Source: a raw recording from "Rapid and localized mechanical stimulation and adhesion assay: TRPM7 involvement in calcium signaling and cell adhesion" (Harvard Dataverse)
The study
The authors vibrate the soft gel beside a human umbilical vein endothelial cell (HUVEC) with a glass probe and measure intracellular calcium. One series varies the gel coating; the other compares siRNA against the ion channel TRPM7 with non-targeting siRNA. Adhesion is measured in separate tests.

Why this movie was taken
It is one of many recordings made because cells vary, and belongs to the non-targeting siRNA control group (siRNA given 2 days earlier). Cells express the Cameleon FRET sensor on fibronectin-coated 20 kPa polyacrylamide at 37 °C. Left: DIC. Right: same field, YPet/ECFP ratio (higher = more calcium), log colours from blue (1.5 or less) through cyan, green and yellow to red (5 or more). Brightness follows sensor fluorescence; colour in dim areas is unreliable. 40x widefield; no scale bar, pixel about 0.4 µm (inferred). The 21 frames are unevenly spaced over 0-673 s: every 30 s in frames 1-7 (0-180 s), about 5-7 s in frames 8-14 (426-463 s), then every 30 s. One stimulus (about 207 Hz, brief) is logged in the unfilmed gap between frames 7 and 8; its exact time and the probe position are not logged. Channels are smoothed and background-subtracted per frame; no bleach or drift correction.

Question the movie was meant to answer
Does the calcium ratio in this control cell differ before and after the stimulus, and if so, where and for how long?

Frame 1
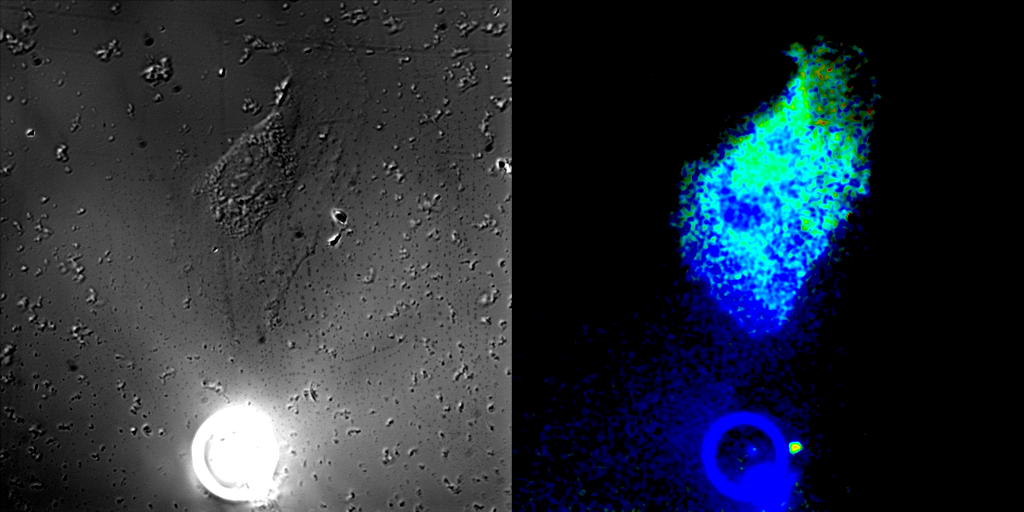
A single endothelial cell is spread on the soft gel, its granular, nucleus-containing body surrounded by a lamella so thin that the sensor shows its extent better than DIC does. Integrins bind the fibronectin coating and couple it to contractile actin, so gel movement should pull on the adhesions, cytoskeleton and membrane. In earlier work on HUVECs on vibrated gels, the calcium response needed extracellular calcium and was reduced by blocking stretch-activated channels, and its spread through the cell needed phospholipase C and ER calcium [PMC3203865]; pumps restore low cytosolic calcium. Cameleon reports the balance, because calcium-bound calmodulin folds onto its partner peptide and increases ECFP-to-YPet energy transfer. Non-targeting siRNA should leave TRPM7 in place, making this a reference for the cell's normal response to vibration.

Before the stimulus, the cell appears to be at rest: the ratio is near 2 around the nucleus and falls to about 1.5-1.7 toward the tapered end, with no clear wave or hot spot. A lower patch lies in the thick perinuclear region. High values at the far, thin end come from dim sensor signal and are not evidence of local calcium entry. The tapered end faces a ring, probably the glass probe, some 30 µm away; its low ratio could be real, or stray light from the glass could be diluting the sensor signal. One frame cannot show whether this baseline is steady.

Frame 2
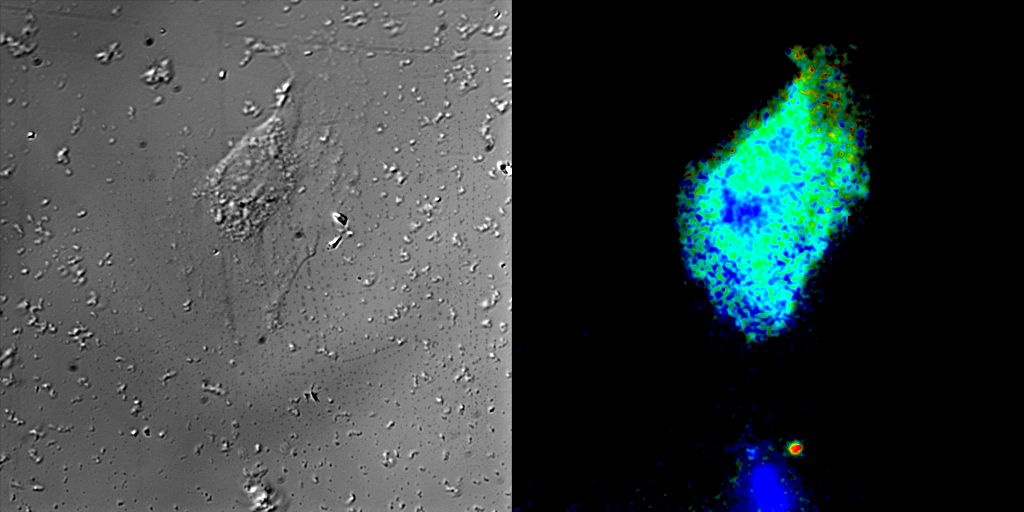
The cell most likely stays at rest, with no calcium wave or local burst in its cytoplasm. The glass probe has left the view, and the tapered end that faced it now reads about 1.8-1.9 instead of 1.5-1.6, a bigger step than the body's, which goes from about 2.0 to 2.1. This supports the earlier suspicion that stray light from the glass was diluting the sensor signal there. The end still reads a little lower than the body, which in such dim lamella need not mean less calcium.

The slightly higher ratio across the cell body is also doubtful as a calcium rise: a bright speck outside the cell, next to where the probe was, shifts upward too, and it has no cytoplasm to respond. A small real rise cannot be excluded. The low perinuclear patch persists, so it probably reflects the thick, organelle-rich region or local sensor behaviour rather than a passing calcium dip.

The cell keeps its outline and its granular body stays in place, so its adhesions show no sign of having been disturbed as the probe left. This frame is a cleaner baseline than the first.

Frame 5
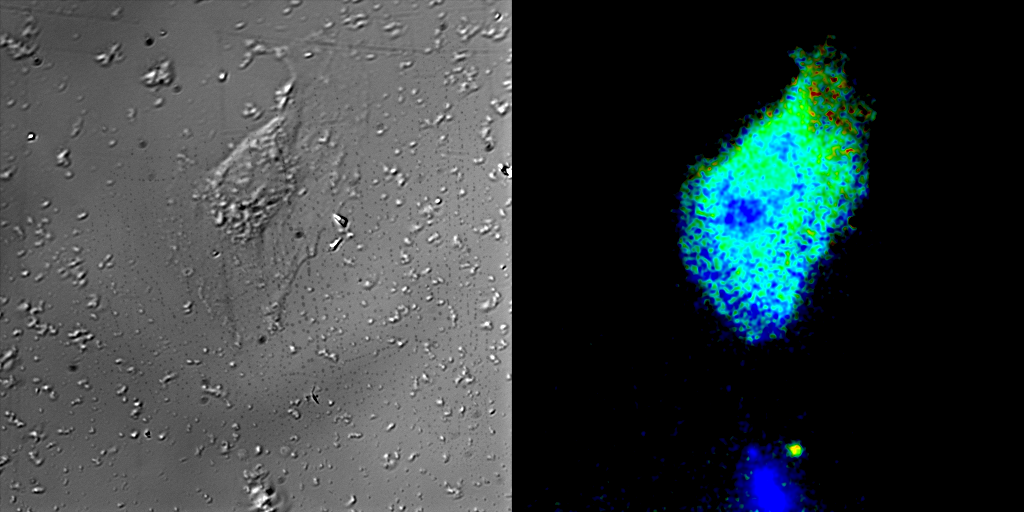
The cell holds a resting calcium level, with entry and release apparently balanced by the pumps. Over the 90 s from frame 2 the ratio stays steady to within a few percent, about 2.1 in the body and 1.8-1.9 at the tapered end, and no wave or lasting hot spot develops. The level reached once the probe had left persists instead of decaying, which fits the removal of stray light better than a passing calcium response. Sampling every 30 s could still miss brief spikes.

The low patch keeps its place beside the nucleus, over granular cytoplasm, while the probable nuclear area reads slightly higher. A patch this stable is hard to explain as a free calcium gradient, because calcium would diffuse across in seconds. Organelle autofluorescence or incompletely matured sensor, adding signal on the ECFP side, are possible causes.

The thin far end only flickers, as expected of dim lamella. The cell's outline and granular body also hold, so this is a usable pre-stimulus baseline.

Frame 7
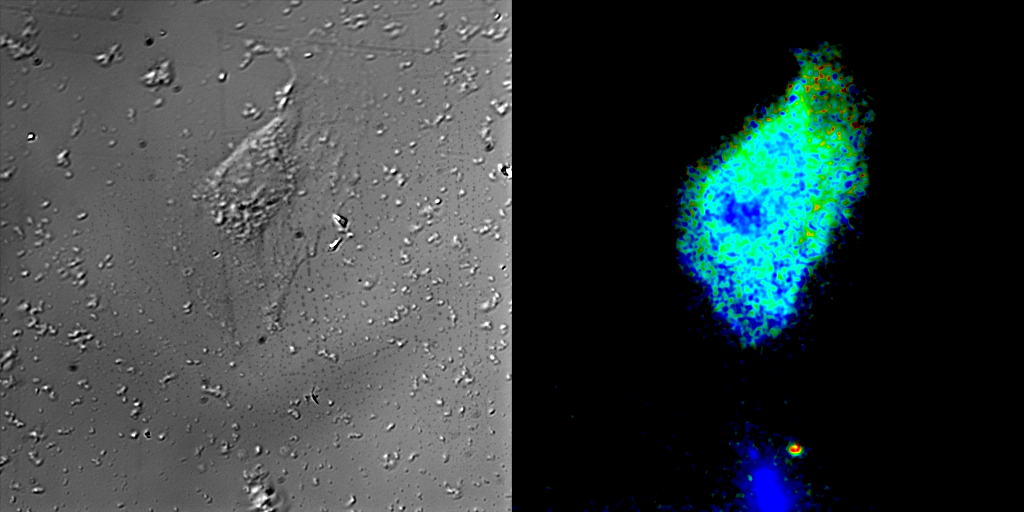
The cell stays at rest to the end of the pre-stimulus series. This is frame 7, so its real time is 180 s and the interval covers 60 s. The ratio holds near 2.1 in the body and 1.8-1.9 at the tapered end, with no wave or spreading rise, so pumps still appear to balance calcium entry and release. The low patch beside the nucleus persists, and a few higher flecks along the thin side margin do not spread, as expected of dim lamella. The outline and granular body hold, showing no sign of contraction or detachment.

The speck outside the cell reads higher while the cytoplasm stays level. That makes it a poorer reference than my 34 s note assumed, although the steady plateau still favours stray light.

The baseline is now set, but vibration comes in the roughly 246 s unfilmed gap before the next frame. The published protocol resumes imaging as soon as the probe is lifted, so most of the gap should precede the stimulus; the onset of any calcium transient, and anything that ends within seconds, would still be missed.

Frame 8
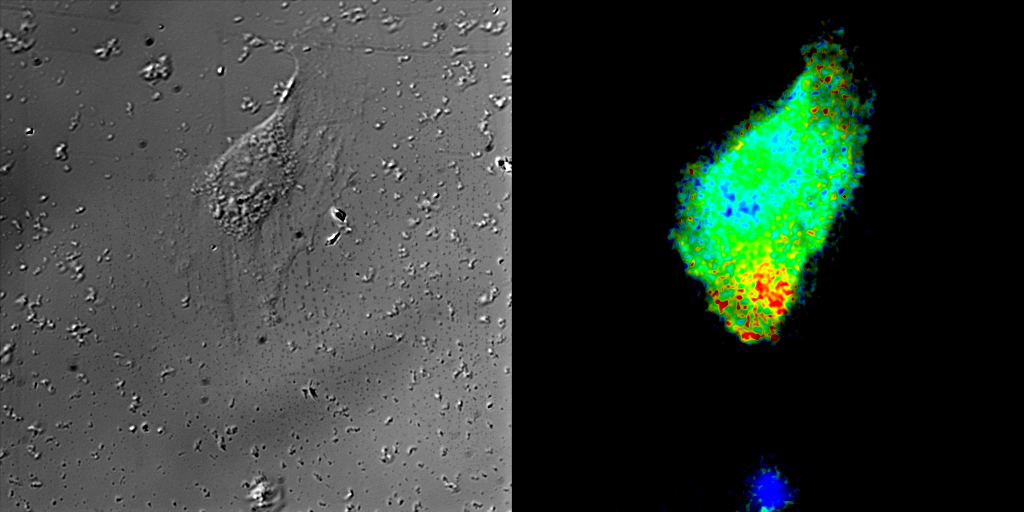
The cell now has raised calcium at the tapered end that faced the probe at the start, probably a response to the vibration. This is frame 8, so its real time is 426 s, the first view after the stimulus. The ratio there averages about 3.8, double its resting 1.9, with spots near the top of the scale. The rise falls off steeply over a few tens of micrometres: the body reads about 2.4 against 2.1 at rest, and the opposite end is up by less than a tenth. By the criterion of earlier vibration work, in which a global response lifts the far third at least half as much as the near third, this is a local response [PMC3203865]. The near-absence of change at the opposite end, rather than the debris beyond the cell, argues against a general ratio shift, because debris reads at the bottom of the scale and part of it has gone.

The low perinuclear patch rises by about a fifth together with the cytoplasm around it and keeps its contrast, so calcium is probably up there too, over a fixed lower offset.

Free calcium would even out over this distance within seconds to tens of seconds, so either the rise is recent, as expected if imaging resumed when the probe lifted, or local entry or release is sustaining it. Stretch-opened channels, possibly TRPM7, IP3-driven ER release or a small membrane tear could all start it; one frame cannot separate them. The outline holds, with no obvious contraction or detachment.

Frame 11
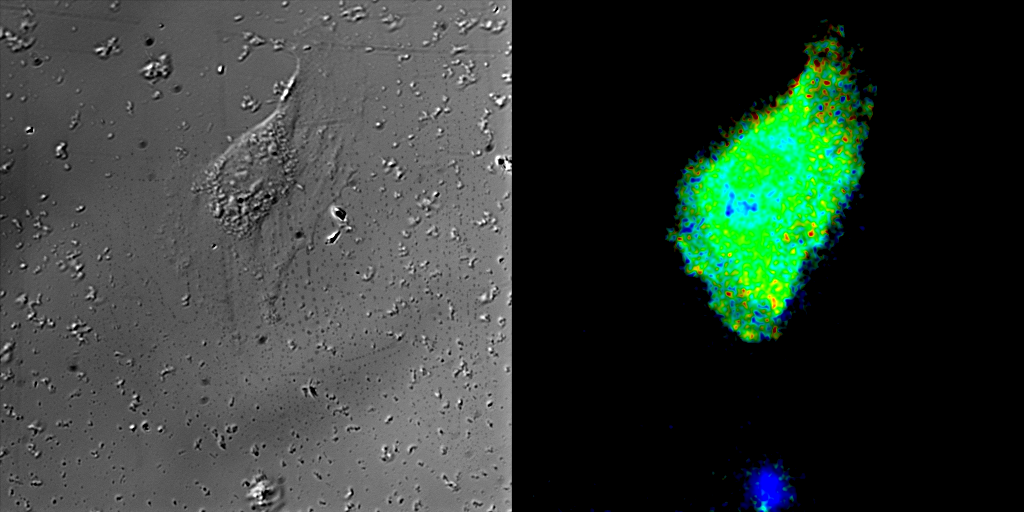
The cell spreads and clears the calcium rise at its probe-facing end. This is frame 11, 446 s real time, so the interval is only about 20 s. The ratio at that end falls steadily from about 3.8 to 2.7, while the body climbs from about 2.4 to 2.55 by 440 s and then levels, some 15-20% above rest. The opposite end also creeps up, so the steep gradient flattens. A fall at the source with a delayed, smaller rise further in fits calcium diffusing out of the thin end into the thicker body. Weak ER release could add to it, but no steep regenerative wave crosses the cell.

So fast a decay means that any entry or release feeding the rise has largely stopped, favouring a recent, brief source over a lasting leak. A tear that resealed quickly remains possible. Plasma-membrane and ER pumps probably remove the calcium, with dilution into the body helping. The outline holds, so retraction does not explain the fall, and a global ratio shift could not lower one end while raising the rest.

The low perinuclear patch moves in step with the cytoplasm around it, so it seems to sense the same calcium from a lower starting value.

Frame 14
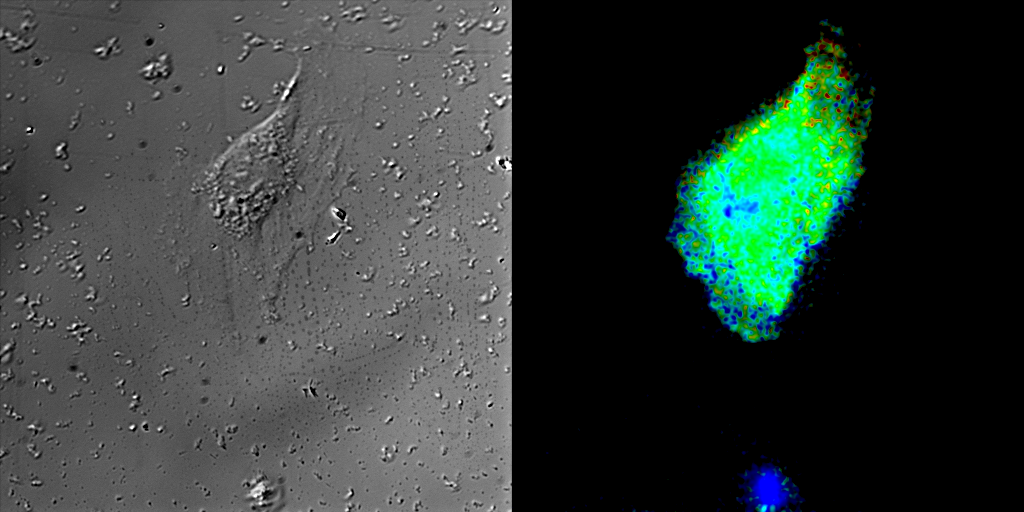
The cell has cleared most of the rise at its probe-facing end, but its calcium is probably still slightly above rest throughout. This is frame 14, 463 s real time, so the interval is only about 17 s. The ratio at that end falls from about 2.7 to 2.3, against 1.9 at rest, with most of the drop in the first 11 s. Since 426 s, half of the local excess has gone in roughly 15-20 s and about four fifths in 37 s. Pumps, with diffusion into the body, therefore outpace any remaining entry, which argues against a persistent strong leak; the onset is unseen.

The body falls more slowly, from about 2.5 to 2.4, still some 13% above its resting 2.1. With the two ends and the body now raised by a similar fraction, calcium has probably evened out across the cell, leaving a small shared excess for the pumps. The low perinuclear patch declines in step. A small shift in background correction could contribute, though the brightest cytoplasm, where it matters least, is raised as well.

Low flecks at the dim margin are not a calcium undershoot, because the end as a whole remains above its baseline. Adhesion and outline appear unchanged.

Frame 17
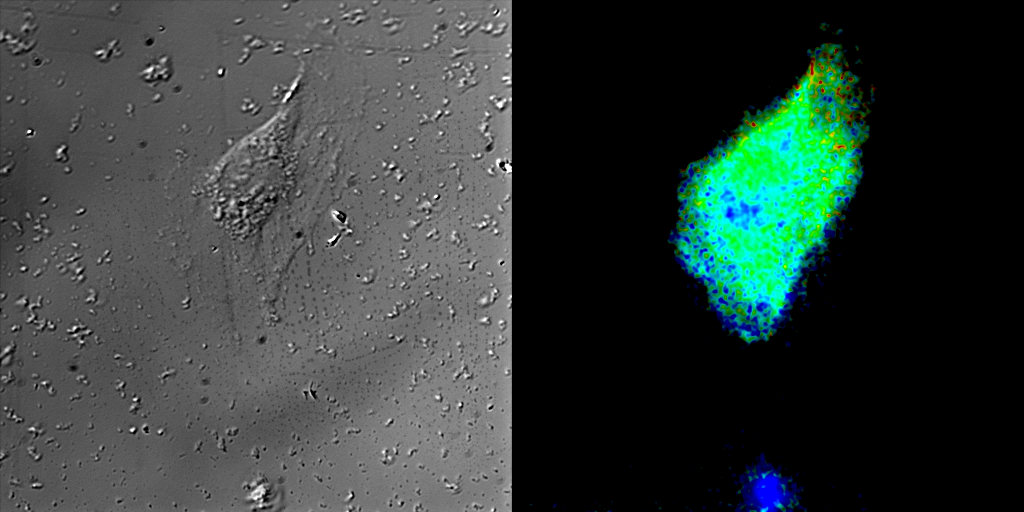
The cell continues a slow return toward resting calcium, with no second rise or spreading wave in these 30 s samples. This is frame 17, 553 s real time, so the interval covers 90 s. The probe-facing end eases from about 2.3 to 2.1 and the body from about 2.4 to 2.35, so both remain roughly 10% above rest. With no visible rebound, a strong continued leak through a damaged membrane looks unlikely, though a weak one, or channel entry nearly balanced by pumps, could prolong this small tail.

The low perinuclear patch declines with the cytoplasm at unchanged contrast. Bleaching of YPet is a poor explanation for the drift: over a similar number of exposures before the stimulus the ratio hardly moved, and the fall is toward the old baseline, not below it. Slow calcium recovery therefore fits better, with per-frame background error as a smaller contributor.

The cell keeps its footprint and granular body, but one stretch of margin beside the tapered end begins to change. A curved ridge, probably the edge or an actin bundle along it, starts to pull inward at its bend, leaving a strand of about 4 µm to a fixed point on the gel. This suggests local tension, not general contraction.

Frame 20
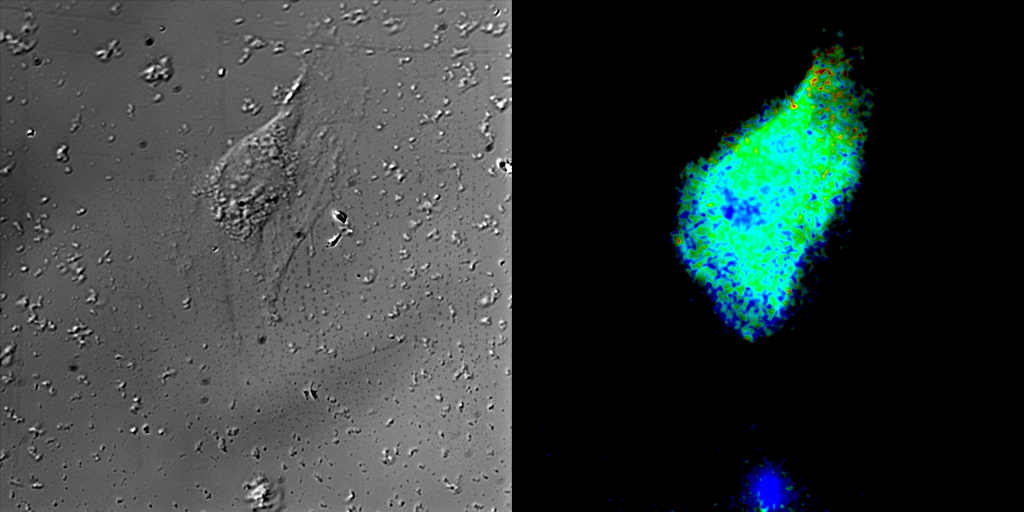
The cell is almost back at resting calcium, about three minutes after most of its local rise cleared. This is frame 20, 643 s real time, so the interval covers 90 s. The body falls from about 2.35 to 2.2 and the probe-facing end from about 2.1 to 2.0, leaving each only some 3-6% above its pre-stimulus level. There is no second rise or wave in the 30 s samples, and single high flecks on the margin do not spread, so they are probably noise in dim lamella.

The decline is broad and the low perinuclear patch follows it at unchanged contrast, so the patch is not deepening on its own. A fall of this size is several times faster than the drift over a similar number of pre-stimulus exposures, which again favours slow pump-driven recovery over YPet bleaching; background error could add to it.

At the margin beside the tapered end, the ridge continues to straighten. Its former bend has moved several micrometres inward, and the strand linking it to the fixed point on the gel has lengthened from about 4 to 9 µm, like a retraction fibre. The edge here probably shortens under actomyosin tension while keeping one anchor; the rest of the outline holds.

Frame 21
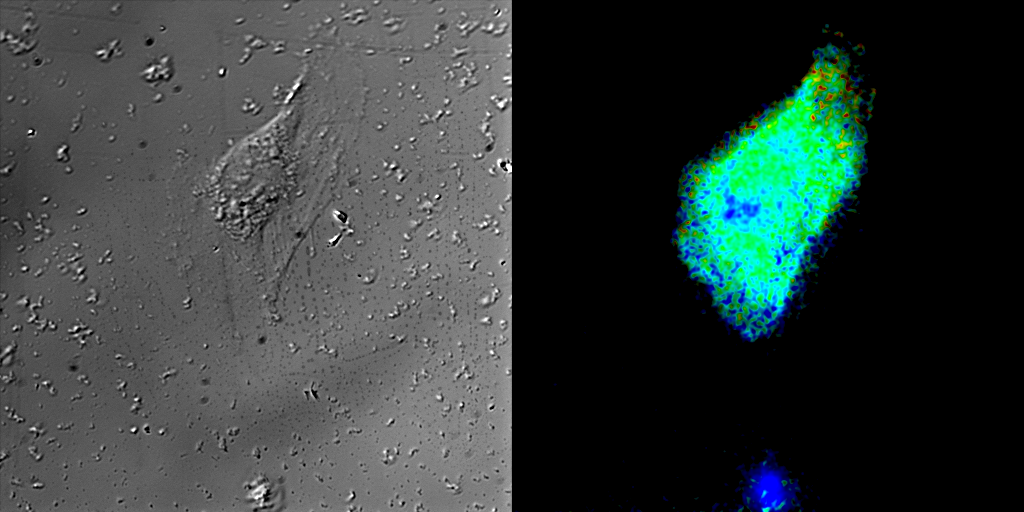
The cell ends the recording close to rest, with no late calcium response. This is frame 21, 673 s real time, 30 s after frame 20. The body reads about 2.25 against 2.1 before the stimulus, and the probe-facing end about 2.0 against 1.9. The whole cell, including the low perinuclear patch, steps up by about 2%, too small and too uniform to read as a new calcium event; per-frame background error could explain it. At the margin beside the tapered end the ridge is now nearly straight, with its strand still anchored to the gel.

For this control cell, the ratio does differ after the stimulus. The probe-facing end had doubled by 426 s and lost about four fifths of that excess by 463 s. The body rose later and less, to about 20% at 440 s, and took minutes to decline to within about 5% of rest. The place suggests vibration triggered it, but the unseen onset leaves its total duration and cause unproven. The recording cannot separate TRPM7 or other channel entry, ER release or a quickly resealed tear. The cell stays attached; only one stretch of margin drew inward, slowly and mostly after the local rise had cleared.

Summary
The endothelial cell couples the fibronectin-coated gel to its actin through integrins, so gel vibration can load its adhesions and membrane. In earlier work on vibrated gels, HUVEC responses needed extracellular calcium and were reduced by blocking stretch-activated channels, and their spread through the cell needed phospholipase C and ER calcium [PMC3203865]. Pumps then reverse the rise. Cameleon's YPet/ECFP ratio reports the balance.

From 30 to 180 s the cell held a steady ratio, about 2.1 in the body and 1.9 at the probe-facing end; the lower reading there at 0 s was probably stray light from the probe. Vibration fell in the unfilmed gap. At 426 s the probe-facing end averaged about 3.8, the body 2.4, and the opposite end had hardly changed. Over the next 14-20 s that end fell while the body rose to about 2.55, so calcium probably diffused inward as pumps removed it. By 463 s about four fifths of the local excess had gone, leaving the whole cell some 10-20% above rest, and this tail faded over minutes. The cell stayed attached, but one stretch of margin later drew inward.

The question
Largely answered, except for the onset. The ratio differs after the stimulus in two ways. First, the probe-facing end doubles: it is raised in frame 8 (426 s), half recovered after about 15-20 s and four fifths recovered by frame 14 (463 s). Second, the body shows a smaller rise, largest at about 20% in frame 10 (440 s) and within about 5% of rest by frames 20-21. Bleaching does not explain this tail, because the ratio hardly drifted before the stimulus; part of it could still be background error. Onset, true peak and total duration are unseen. Location and timing suggest vibration as the trigger, and another control cell (2011-01-06, cell 1) also brightened locally at its edge and recovered in about 30 s, but a third (2011-01-10, cell 3) showed no clear rise. One cell cannot separate TRPM7, other channels, ER release or a brief tear.

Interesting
1. The strong rise stays at one end: the far third gains only about an eighth as much as the near third. In earlier work, 80% of untreated cells responded globally, and emptying the ER or blocking phospholipase C left mostly local responses [PMC3203865]. This cell may therefore have had channel entry with little ER amplification. High confidence in the place, low in the mechanism. Test: image quickly through the stimulus, and compare calcium-free medium with ER depletion.

2. A low-ratio patch beside the nucleus rises and falls in step with its surroundings at constant contrast. It probably senses the same calcium with an added offset, such as organelle autofluorescence or immature sensor. Confident that it tracks, unsure why it is low. Test: image sensor-free cells, label organelles, and calibrate with ionomycin and BAPTA.

3. The margin beside the tapered end straightens after 463 s: its bend pulls several micrometres inward and leaves a strand of about 9 µm anchored to the gel, like a retraction fibre. Actomyosin tension is the likely cause, but the link to vibration or calcium is unproven. Good confidence in the movement, low in the cause. Test: film labelled actin with traction beads, with and without stimulation and with myosin inhibited.

